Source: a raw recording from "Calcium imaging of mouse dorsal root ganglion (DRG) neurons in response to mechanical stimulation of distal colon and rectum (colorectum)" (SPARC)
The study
The authors image whole DRGs still connected to the mouse colorectum ex vivo, apply distension (15 and 60 mmHg), mucosal shear (20-30 ml/min) and then chemicals, and map responding neurons across thoracolumbar and lumbosacral ganglia.

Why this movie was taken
It is one of many recordings covering ganglia, stimuli and mice. It shows the T12 DRG of mouse 20200602 (male, 26.4 weeks, zymosan group); the file name indicates mucosal shear. "Lyr2" may mean a second focal layer (unsure). VGLUT2 sensory neurons express GCaMP6f (brighter when calcium rises); only a small share serve the colon. Widefield. Top: fluorescence as deposited, reduced in size. Bottom: same field, aligned, showing each spot's rise over its baseline relative to its surroundings (black none, white 4%), lightly smoothed; whole-field changes are hidden, and movement, focus shifts, debris or dust can also light it up. 175 frames over 0 to 33.9 s, one kept in 16 of 2800, so brief events can be missed. Stimulus onset and scale not recorded; the record's frame rate does not fit this file. It may be uneventful.

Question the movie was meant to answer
Do any neurons in this ganglion change calcium during mucosal shear, and if so which, when and for how long?

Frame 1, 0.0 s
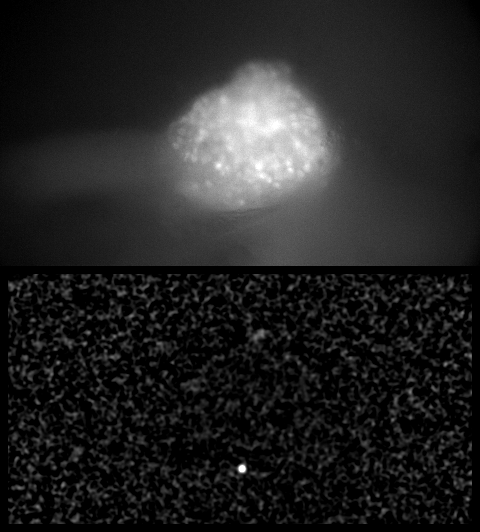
This T12 dorsal root ganglion is a cluster of sensory cell bodies, each sending one axon branch to peripheral tissue and another into the spinal cord. The faint band leaving one side is probably its nerve or root, out of focus. Most of its neurons serve skin, muscle and other targets, and only a few reach the colon. Shear across the mucosa should open mechanically gated channels in those colonic endings. Spikes would then travel to the ganglion and invade the soma, where voltage-gated calcium channels admit calcium and GCaMP6f brightens, typically rising quickly and decaying over about a second or more. Zymosan is commonly used to sensitize colonic afferents, though one ganglion cannot test that.

Many somata are packed through the ganglion, and their differing resting brightness probably reflects indicator expression, depth and out-of-focus light as much as calcium. Nearly all sit at baseline. The exception is one soma-sized spot at the ganglion's margin, coinciding with a discrete cell in the raw image and already at or above the 4% ceiling. That neuron probably holds raised calcium, from spontaneous firing or from shear already under way. Because the onset of shear is unrecorded, this frame cannot separate the two, and the cell's time course must also exclude a local focus shift.

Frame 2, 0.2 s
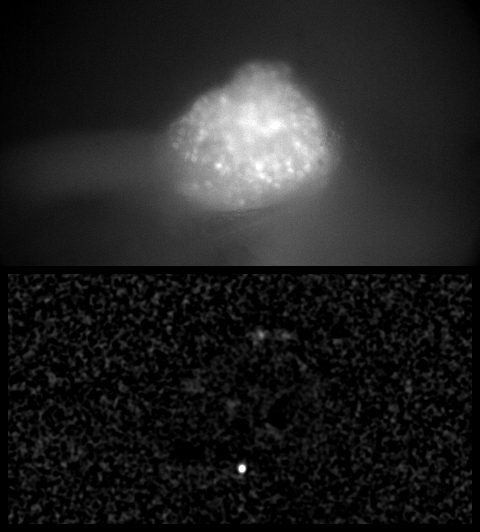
The marginal neuron already seems to be clearing its calcium. Its signal is still at the display ceiling 0.2 s later, but the raw fluorescence of the same soma has slipped from about 14% to about 12% above its own later resting level, so the ceiling is hiding a decline. Two independent raw images showing the raised cell argue against single-frame noise, and the cell's pumps and buffers usually need longer than this to bring GCaMP6f back down. Two samples are too few to say whether firing has stopped, and a focus difference at this one spot remains possible.

No other neuron clearly joins it. Two faint, diffuse patches lie along the opposite edge of the ganglion, one of them already hinted at in the first frame. They are far weaker, lack a crisp soma outline and follow the tissue border, so slight movement is at least as likely as calcium entry. So far there is no sign of several afferents being recruited together.

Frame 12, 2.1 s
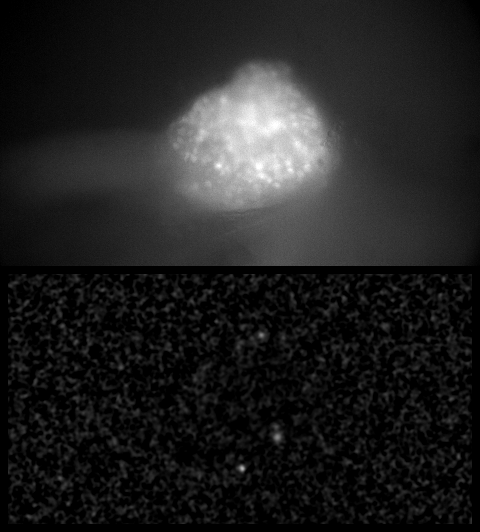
The marginal neuron is now clearing its calcium. Its signal shrinks step by step from above the ceiling to well below it over about 2 s, and the cell also fades in the raw image while its neighbours stay put. This smooth, single-cell decline supports a genuine calcium transient and makes a focus shift less likely. Firing has probably stopped or slowed, letting membrane pumps, exchangers and internal stores remove calcium faster than it enters. Its onset came before the recording, so it still cannot be tied to shear.

Meanwhile a second site, deeper within the ganglion among bright somata, builds over roughly the last half second to a moderate level, with a fainter lobe beside it. One neuron, or two adjacent ones, may be starting to fire. Because bright cell edges there could also light up with slight movement, this needs to persist or decay like the first. The patch at the opposite edge stays weak and does not develop into a transient.

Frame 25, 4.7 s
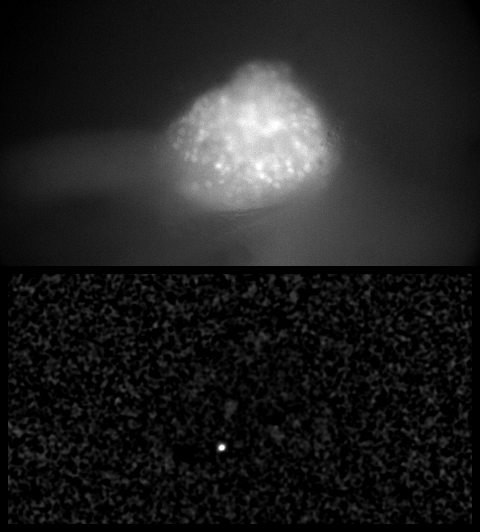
A second neuron is now loading calcium before the marginal one has fully cleared. The marginal soma is down to a weak remnant by 3 s and is lost in background by about 4 s. Meanwhile, a short distance inward in the same part of the ganglion, a compact, soma-sized spot emerges at about 2.7 s. It climbs in steps to the display ceiling by about 4.3 s, with raw fluorescence still rising at 4.5 s. A single spike would normally raise GCaMP6f fluorescence within a fraction of a second. A stepped climb lasting about 2 s therefore suggests repeated spikes, each adding calcium before the last is cleared. Its onset falls within the recording, but without the stimulus time it could be shear-evoked or spontaneous. The two cells' transients overlap only at their tails, which gives no sign of shared recruitment.

The deeper site among bright somata peaks at about 2.3 s, roughly 3% above rest, and has lost over half of that by 3.5 s. The diffuse edge patch stays level until nearly 4 s, so the two do not fade together. A fast rise and a decay of about a second at a compact place make a real transient of a spike or two plausible there, although bright cell edges keep it uncertain. Its fainter neighbouring lobe lingers.

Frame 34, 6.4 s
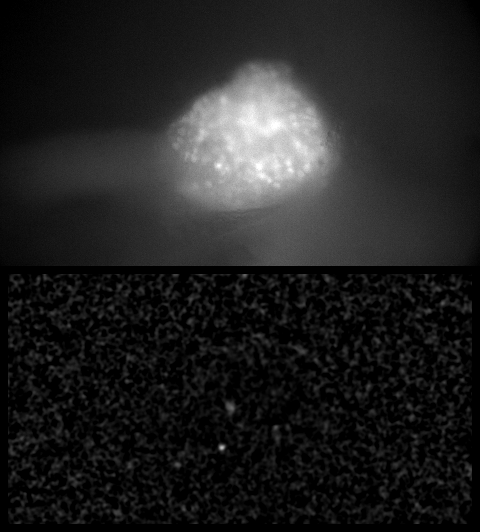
The second neuron has stopped adding calcium and is now clearing it. Its soma stays at or near the display ceiling until about 5.3 s, then dims step by step to a clear but much weaker spot at 6.4 s. That fixed, soma-sized rise and smooth fall support a real transient rather than movement. Firing probably ended or slowed around 5 s, after which extrusion and uptake into stores outpaced entry. The decline resembles the marginal neuron's, as expected if both are recovering from short bursts, though clipping hides the true peak and start of decay.

Nearer the ganglion's middle, a broader, softer patch, already faint at 4.7 s, strengthens gradually to a moderate level by about 5.8 s and holds. An out-of-focus neuron with slowly rising calcium could produce this, but so could slight tissue movement, and another weak patch flickers nearby. So far activity remains sparse and staggered, with no volley marking a shear onset.

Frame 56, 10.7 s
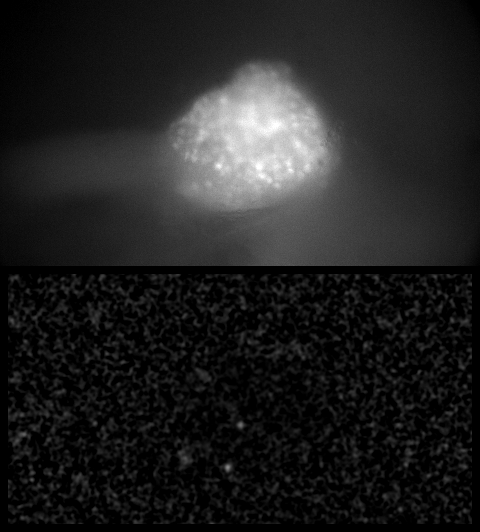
The second neuron has finished clearing its calcium. It dims to a faint spot by 7.6 s and reaches background at about 8.4 s, so its whole transient lasted nearly 6 s. The broader patch nearer the middle holds until about 7.4 s and fades by about 9.2 s. That separate rise and fall fits an out-of-focus neuron, and a recording of this ganglion at another focal setting has a strong, compact transient at the same place. That makes tissue movement the weaker explanation.

Another cell then probably begins firing: a compact spot between that patch and the margin, hinted at from about 6 s, strengthens from 8.2 s and stays moderate from 9.2 to 10.7 s. A plateau without clear decay suggests continued spikes roughly balancing calcium removal, but the signal is weak and changes slowly, so movement is not excluded. From about 10.1 s a further compact spot rises beside the marginal neuron and is clear by 10.7 s. It lies more than a soma's width away from that cell, so it is a neighbour, not the same neuron firing again.

A broad, soft patch toward the nerve or root appears from about 6.2 s and persists; it could be deep activity or movement. Activity remains sparse and staggered, without a shared onset.

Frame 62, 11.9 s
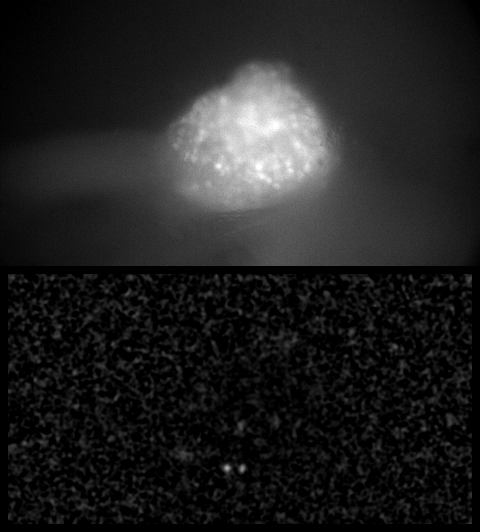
Two neighbouring neurons near the ganglion's margin have loaded calcium almost together, and one of them is the marginal neuron firing again. Its neighbour, rising since about 10.1 s, is near its peak by 11.1 s and holds to 11.7 s. The marginal neuron is silent until 11.1 s, then jumps within about 0.4 s to roughly 5% above rest, in exactly the place where it cleared its first load; it is already dimming by 11.9 s. That quick rise and early fall would fit a very short burst or even a single spike, while the neighbour's slower climb suggests a longer train. Their different onsets and shapes argue against one tissue shift lighting both.

Such close timing could reflect a shared input such as shear, or chance. In mice, colonic inflammation increases gap-junction coupling among DRG satellite glia, and direct coupling between neurons in a minority (PMC4602093), but two cells cannot show that here.

The weaker cell farther inward dips slightly but persists. There is still no ganglion-wide volley.

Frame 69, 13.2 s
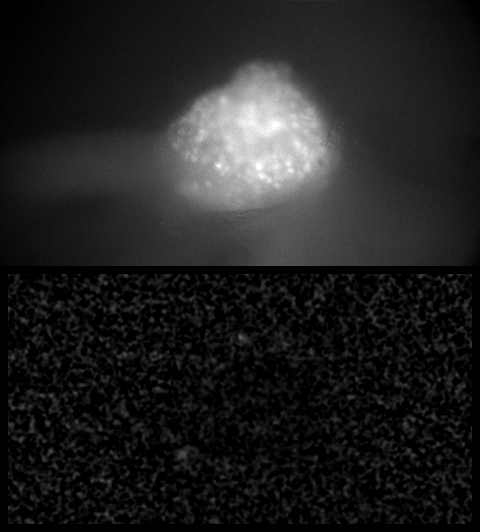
The marginal neuron and its neighbour have stopped loading calcium and are now clearing it. The marginal neuron leads: it is at under two thirds of its second peak by 12.1 s and nearly lost by 12.9 s. The neighbour dims more slowly, is still clear at 12.7 s and has sunk to a faint remnant by 13.2 s. The marginal cell's burst was probably the shorter one, and differences in calcium removal could add to the offset. Falling in place at different rates favours two real transients over a single tissue shift, but does not reveal whether they shared an input.

The weaker cell farther inward remains until about 12.7 s and then fades over about half a second, as removal overtakes entry.

On the ganglion's side nearer the nerve or root, the broad patch that has been present for several seconds persists without building further. An out-of-focus neuron could hold a small calcium load there, but slow movement is equally possible. A faint spot at the opposite border peaks at about 13.2 s and is too recent to interpret.

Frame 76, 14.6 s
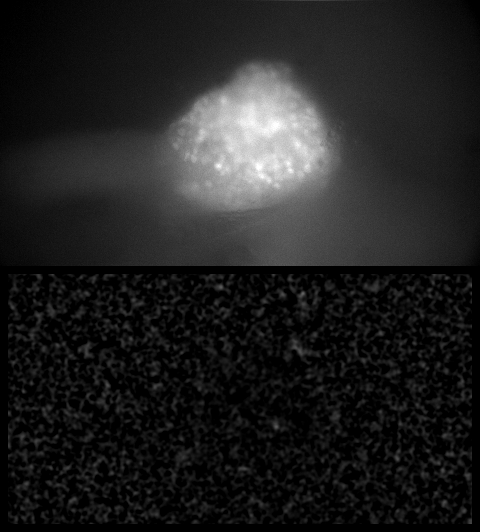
The marginal neuron probably fires a third time, weakly. Its spot returns in the same place at 13.4 s, peaks at about 13.8 s at up to 3% above rest and is fading by 14.6 s. In comparable mouse ganglia a single action potential usually raises somatic GCaMP6f by more than 3%, with recovery in 1 to 2 s (PMC6513768), so one spike could be enough. Its neighbour does not join in and stays at a faint remnant. A small rise of about 1% also shows briefly in a soma toward the nerve or root, too weak to call firing. The strong transients are therefore over, but the ganglion is not silent.

The broad patch on the side nearer the nerve or root lingers weakly. The faint spot at the opposite border is gone by about 14 s.

A small spot among bright somata deeper in the ganglion appears at about 14.2 s and strengthens to 14.6 s, possibly a neuron starting to fire. Faint patches also arise at the border and just beyond the ganglion, where no somata are visible, so slight movement may be contributing. If shear is under way, it is not driving obvious sustained firing in this focal plane.

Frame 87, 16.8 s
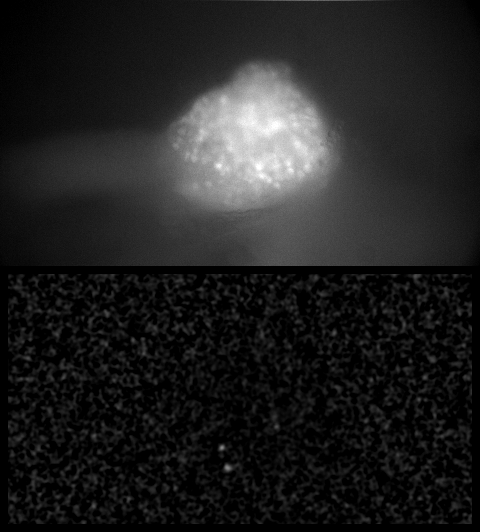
Two neurons that fired earlier are now firing again, in the dim part of the ganglion between the bright somata and the margin. The inward one is the second neuron, silent for over 7 s: its spot emerges at about 15.8 to 16.0 s and peaks at 16.4 s, nearly 4% above rest. The other is the marginal neuron's neighbour, which stays weak until 16.4 s and is strong by 16.8 s. Each spot returns to the place it occupied in its first transient. These offset rises are expected when spikes open somatic calcium channels, and they fit one tissue shift poorly, though their decay is still to be seen. The marginal neuron, which partnered the neighbour last time, does not join. The pairing has therefore changed, which gives little support to a fixed coupling of two cells; shared input or chance remains possible.

The deeper spot is strongest around 15.0 to 15.8 s, then weakens but lingers. That would fit a neuron with a small calcium load, although bright cell edges nearby make movement possible. The broad patch toward the nerve side lingers, still without a soma outline. Recruitment remains sparse.

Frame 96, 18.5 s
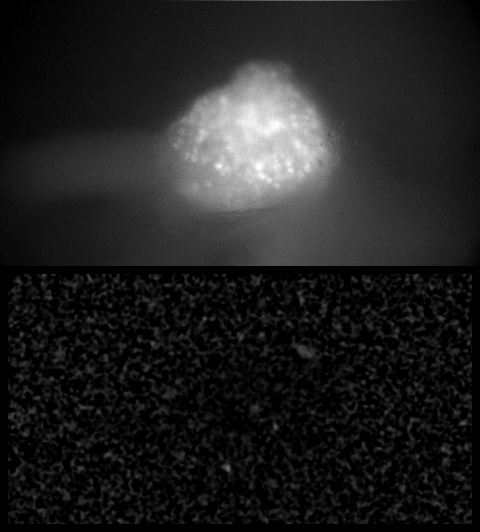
The two neurons that lit up together are now parting ways. The second neuron, farther inward, clears its calcium first: it has lost about half its signal by 17.1 s, lingers faintly to 17.5 s and is in background by 18.1 s. The whole transient lasted about 2 s, which would fit one spike or a very short burst, because somatic GCaMP6f in comparable ganglia takes 1 to 2 s to recover from a spike (PMC6513768). Its first transient, nearly 6 s long, therefore needed a longer train. The marginal neuron's neighbour keeps rising to 17.3 s and stays strong until about 18.1 s, then dims but remains visible at 18.5 s. It probably fired longer, holding calcium up until removal overtook entry, although slower clearance could contribute. Both fade in place on different schedules, which supports two separate neuronal transients over a tissue shift. A shared trigger is still possible, but it did not impose the same duration.

The weak deeper spot persists without growing. Diffuse patches come and go near the ganglion's middle and along the opposite border, so slight movement is likely there. There is still no broader recruitment.

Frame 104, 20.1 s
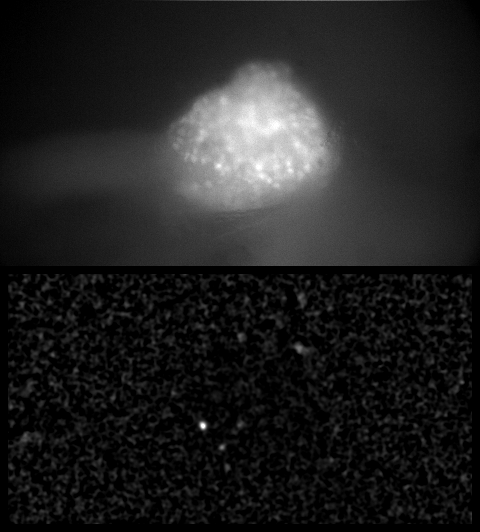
A new neuron is now loading calcium strongly, on the side of the ganglion nearer the nerve or root, where the somata become sparser. Its compact spot is faint at 19.1 s, jumps by 19.3 s and reaches the display ceiling by 19.7 s, with raw fluorescence about 6 to 7% above rest. This climb in a fixed, soma-sized place suggests a short train of spikes adding calcium faster than it is removed, although its decay is still to come.

The second neuron, closer to the margin, fires again: its spot emerges at 19.3 s in the place of its two earlier transients and peaks by 19.9 s at about 3%. The marginal neuron's neighbour has sunk to a faint trace that has not quite cleared.

At the opposite border a compact spot strengthens from about 18.3 s, peaks at 19.3 to 19.5 s near 5% and falls by 20.1 s. Its soma-like size and smooth course make a neuron more likely than movement, although the steep tissue edge keeps this uncertain. A patch farther along the border flickers abruptly and is better explained by movement. The weak deeper spot is lost. Three probable onsets thus fall within about a second, closer than before, yet far short of a ganglion-wide volley.

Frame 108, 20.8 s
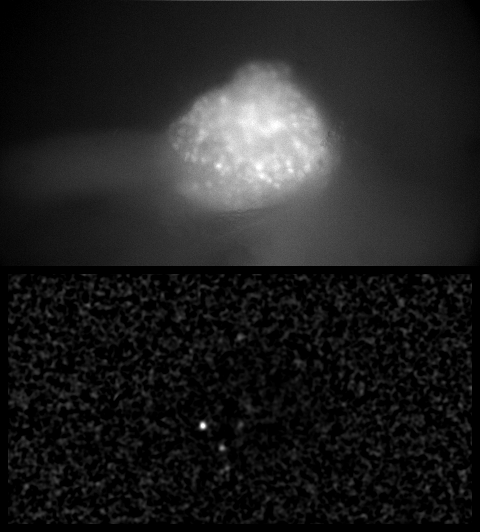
The neuron on the side nearer the nerve or root is holding its calcium high. Its spot stays fixed at the display ceiling, and its raw fluorescence, which does not clip, stays level at about 7% above rest through 20.8 s. Spikes are therefore probably still arriving often enough to offset extrusion and uptake into stores.

The second neuron fires again before it has finished clearing. Its signal falls by about a third to 20.5 s, then rebounds by 20.8 s to a level at least as high as before. New spikes topping up a decaying load would produce exactly this, and the raw fluorescence shows the same dip and recovery. A faint trace just beyond it, at the place of the marginal neuron's neighbour, dips and returns similarly but is too weak to convince.

The compact spot at the opposite border brightens a second time at about 20.5 s and weakens by 20.8 s, as a soma receiving a few more spikes might. The diffuse patch beside it vanishes between 20.3 and 20.5 s while the strong neuron is unchanged, so that neuron's signal does not follow whatever moved there. No further neurons are clearly recruited.

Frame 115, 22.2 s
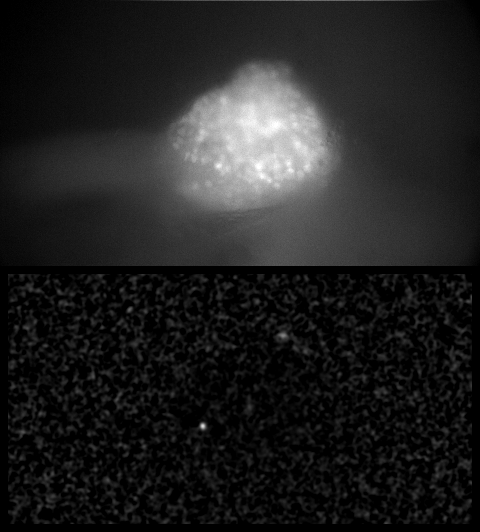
The neuron on the side nearer the nerve or root is now clearing its calcium. Its compact spot stays at the display ceiling until about 21.6 s, but the ceiling hides the start of the fall: raw fluorescence slips below its plateau of about 7% by 21.2 s and is down to about 5% at 22.2 s, without the spot shifting. Spike firing has probably slowed or stopped, so extrusion and uptake into stores now outpace entry. The climb, plateau and onset of decay in one fixed soma support a real transient, already about 3 s long, which would fit a train of spikes better than a single one.

The second neuron, closer to the margin, fades steadily from about 21.2 s and is nearly lost by 22.2 s, completing its latest small transient. The trace just beyond it also weakens.

At the opposite border, the small spot fades out between 21.2 and 21.6 s. A broader patch appears farther along by 21.8 s and holds at about 3% above rest. It lacks a clear soma outline, so it could be an out-of-focus neuron or slight movement.

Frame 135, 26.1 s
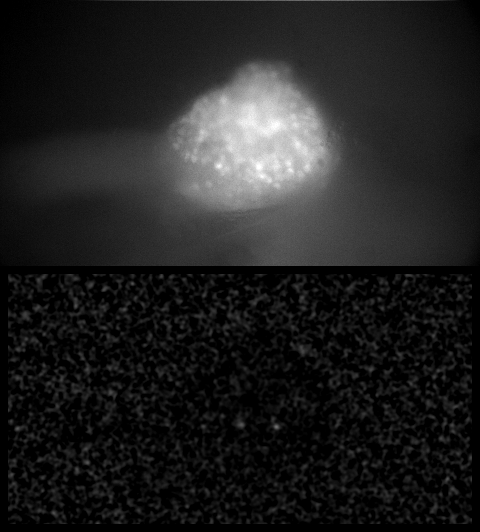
The neuron on the side nearer the nerve or root has cleared most of its calcium by 24.2 s and then loses the rest slowly. Its soma dims in place through 22.8 and 23.6 s, and a remnant of little more than 1% above rest persists to about 25.3 s, more than 6 s after the signal first emerged. The fall alone takes about 4 s, longer than GCaMP6f usually needs after one spike. A train of spikes probably left a large load for pumps and stores to remove, perhaps with a few late spikes slowing the decline.

No strong transient follows, so that burst did not spread obviously to neighbours. The patch at the opposite border holds to about 23.4 s, then drops within a second and trails off weakly; an out-of-focus neuron and slight movement both remain possible.

Two weak spots develop among the bright somata deeper in the ganglion, one after the other. The first, where the weak inward cell had been, is visible from about 24.5 s and holds. The second emerges at about 25.5 s and is clear by 26.1 s. Their staggered onset argues against one shift of the tissue lighting both, but such weak signals beside bright cell edges remain uncertain.

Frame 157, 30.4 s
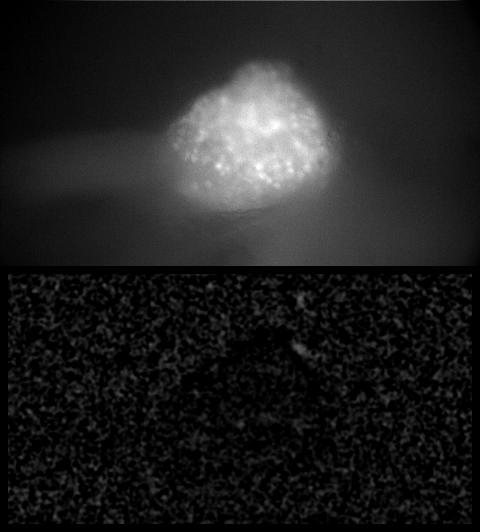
The two weakly active neurons deeper in the ganglion now follow different schedules. One weakens from about 27 s and is lost by 28.2 to 28.8 s. The other is at its clearest around 27.1 to 27.7 s, then settles to a weak plateau that still stands above background at 30.4 s. Staying in place but fading separately makes two real transients more likely than a single tissue shift, though such weak signals beside bright cell edges remain uncertain. The longer signal, over 5 s at low level, would need repeated spikes if it is calcium, since a single spike should have cleared within a second or two; its slow course also leaves room for gradual movement. A brief, faint trace of under 1% at the marginal neuron's neighbour, around 26.5 to 27.7 s, is too weak to count as firing.

At 30.4 s an elongated patch lies along the opposite border with a darker strip beside it, and another patch lies outside the ganglion, where no somata are visible. That pattern fits the tissue edge shifting, not a neuron firing. No strong transient occurs among the sampled frames, so the ganglion is largely quiet.

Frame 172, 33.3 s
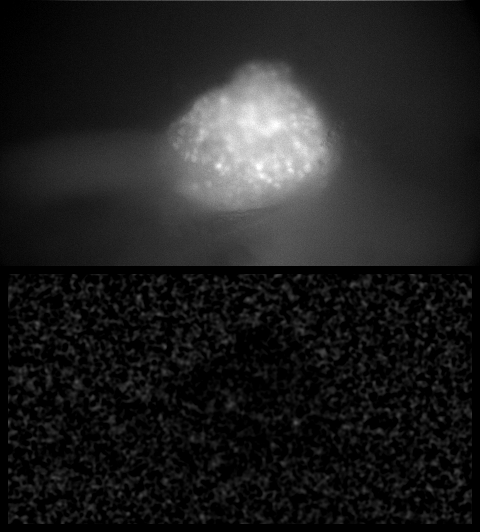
The ganglion settles to baseline, and no neuron clearly loads calcium in this interval. The last of the two weakly active deeper neurons holds a faint signal to about 31.8 s and is lost by 32.3 s. The border patch and the one outside the ganglion are gone by 31 s, too abruptly for a typical GCaMP6f decay, which supports tissue movement.

A faint, soft spot near the ganglion's middle appears at about 32.5 s, where the earlier broad patch lay, so the same out-of-focus neuron may be slightly active again; it is about 1% above rest and already weaker at 33.3 s. Another small spot among bright somata is at its clearest then. Both are close to noise.

Across the movie, a handful of neurons probably fired in short bursts, each raising calcium for roughly two to six seconds. Several fired more than once from the same soma, and none held calcium up throughout. Sustained shear might have been expected to drive longer or more synchronous firing. Without its timing, these bursts could be shear-evoked or spontaneous, and zymosan's contribution cannot be judged.

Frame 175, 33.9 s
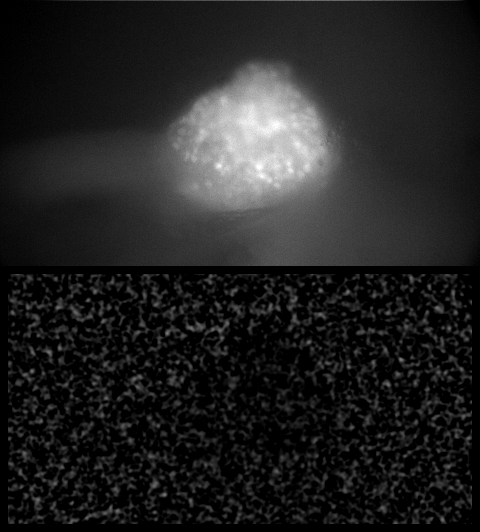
The ganglion ends the recording at baseline, with no neuron visibly loading or clearing calcium. The two faint spots at 33.3 s, one near the middle and one among bright somata, do not grow, and by 33.7 s neither stands out from the background. A spike or two could leave so small a trace, but noise is now the likelier reading, which weakens my suggestion that either was a neuron firing. The grain that strengthens at 33.9 s is as strong outside the ganglion, where there are no somata, so it is noise and not late recruitment.

None of the earlier active cells fires again here. This quiet shows that their bursts left no lasting calcium rise in this focal plane. It cannot show whether shear had stopped, was continuing without driving these cells, or was never their trigger.

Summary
Sensory neurons in this T12 ganglion should relay colonic shear as spikes that invade the soma, open voltage-gated calcium channels and brighten GCaMP6f until pumps and stores remove the calcium. Here most somata stayed at baseline, while four compact, fixed somata on one side of the ganglion gave the clear transients, and three of them fired more than once. The marginal neuron was already loaded at 0 s, cleared by about 4 s, fired again at 11.1–12.9 s and probably weakly at 13.4–15 s. The second neuron loaded from 2.7 s, cleared by 8.4 s, and fired again at 15.8–18 s and, in two steps, at 19.3–22.4 s. The marginal neuron's neighbour fired from about 10.1 to 13 s and again from 16 s, strongest at 17.3–18.1 s, with a weak tail to about 22 s. The nerve-side neuron climbed from 19.1 s, held a plateau near 7% above rest until about 21 s and cleared by about 25.5 s. Weaker candidates were a deeper site at 1.4–4 s, a soft patch in the middle at 5–9 s, an inward spot at 8–13 and 24–32 s, another deep spot at 14–19.5 and 25.5–28.5 s, and a border spot at 18.3–21.4 s. The ganglion ended quiet. The abruptly flickering border patch was probably movement; other broad patches are unresolved.

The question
Partly. At least four neurons changed calcium during the recording, for roughly two to six seconds at a time, in repeated, staggered bursts. The times rest on the frame-derived clock, and would be about a sixth shorter if this file was taken at the 100 frames per second of a related study (PMC6513768). The movie cannot show that shear caused the bursts: stimulus onset is unrecorded, no common onset appears, and the first neuron was active before recording. In the recording of this ganglion at the same focal setting labelled as probable distension, the nerve-side neuron and the marginal neuron's neighbour also fire repeatedly, while the marginal and second neurons stay quiet. The first two may therefore be spontaneously active or respond to several stimuli; the other two are the better candidates for shear responses, but one recording of each cannot prove it. Nor does it show that these cells serve the colon: tracing puts mouse distal colorectal neurons mainly in T13–L1 and L5–S1 (cited in PMC6513768), so few would be expected in T12. Skipped frames could hide brief responses.

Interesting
Repeated bursts come from the same cells: the marginal and second neurons each return two or more times in the same place, as does the marginal neuron's neighbour. I am confident of these matches, not of the cause, which could be spontaneous discharge or pulsatile input. Full-rate traces, with and without shear, would test it.

Focal depth decides which cells are seen. None of the four clear cells is active in the two first-layer recordings of this ganglion, whereas the soft patch in the middle and the border spot coincide with places that give strong, compact transients there. Both are therefore probably neurons, the patch out of focus here. The four clear cells also lie in dim tissue, where a bright background shrinks relative signals less. I am moderately sure of this pattern; imaging several depths at once, then KCl to depolarize all cells, would test it.

Onsets sometimes cluster: two cells near 10–11 s, two near 16 s, and probably three within about a second near 19 s. The partners change, so a fixed coupled pair is unlikely; shared input, satellite-glial coupling or chance could explain it, with low confidence. Shuffled event times, gap-junction block and retrograde tracing from the colon would help distinguish them.

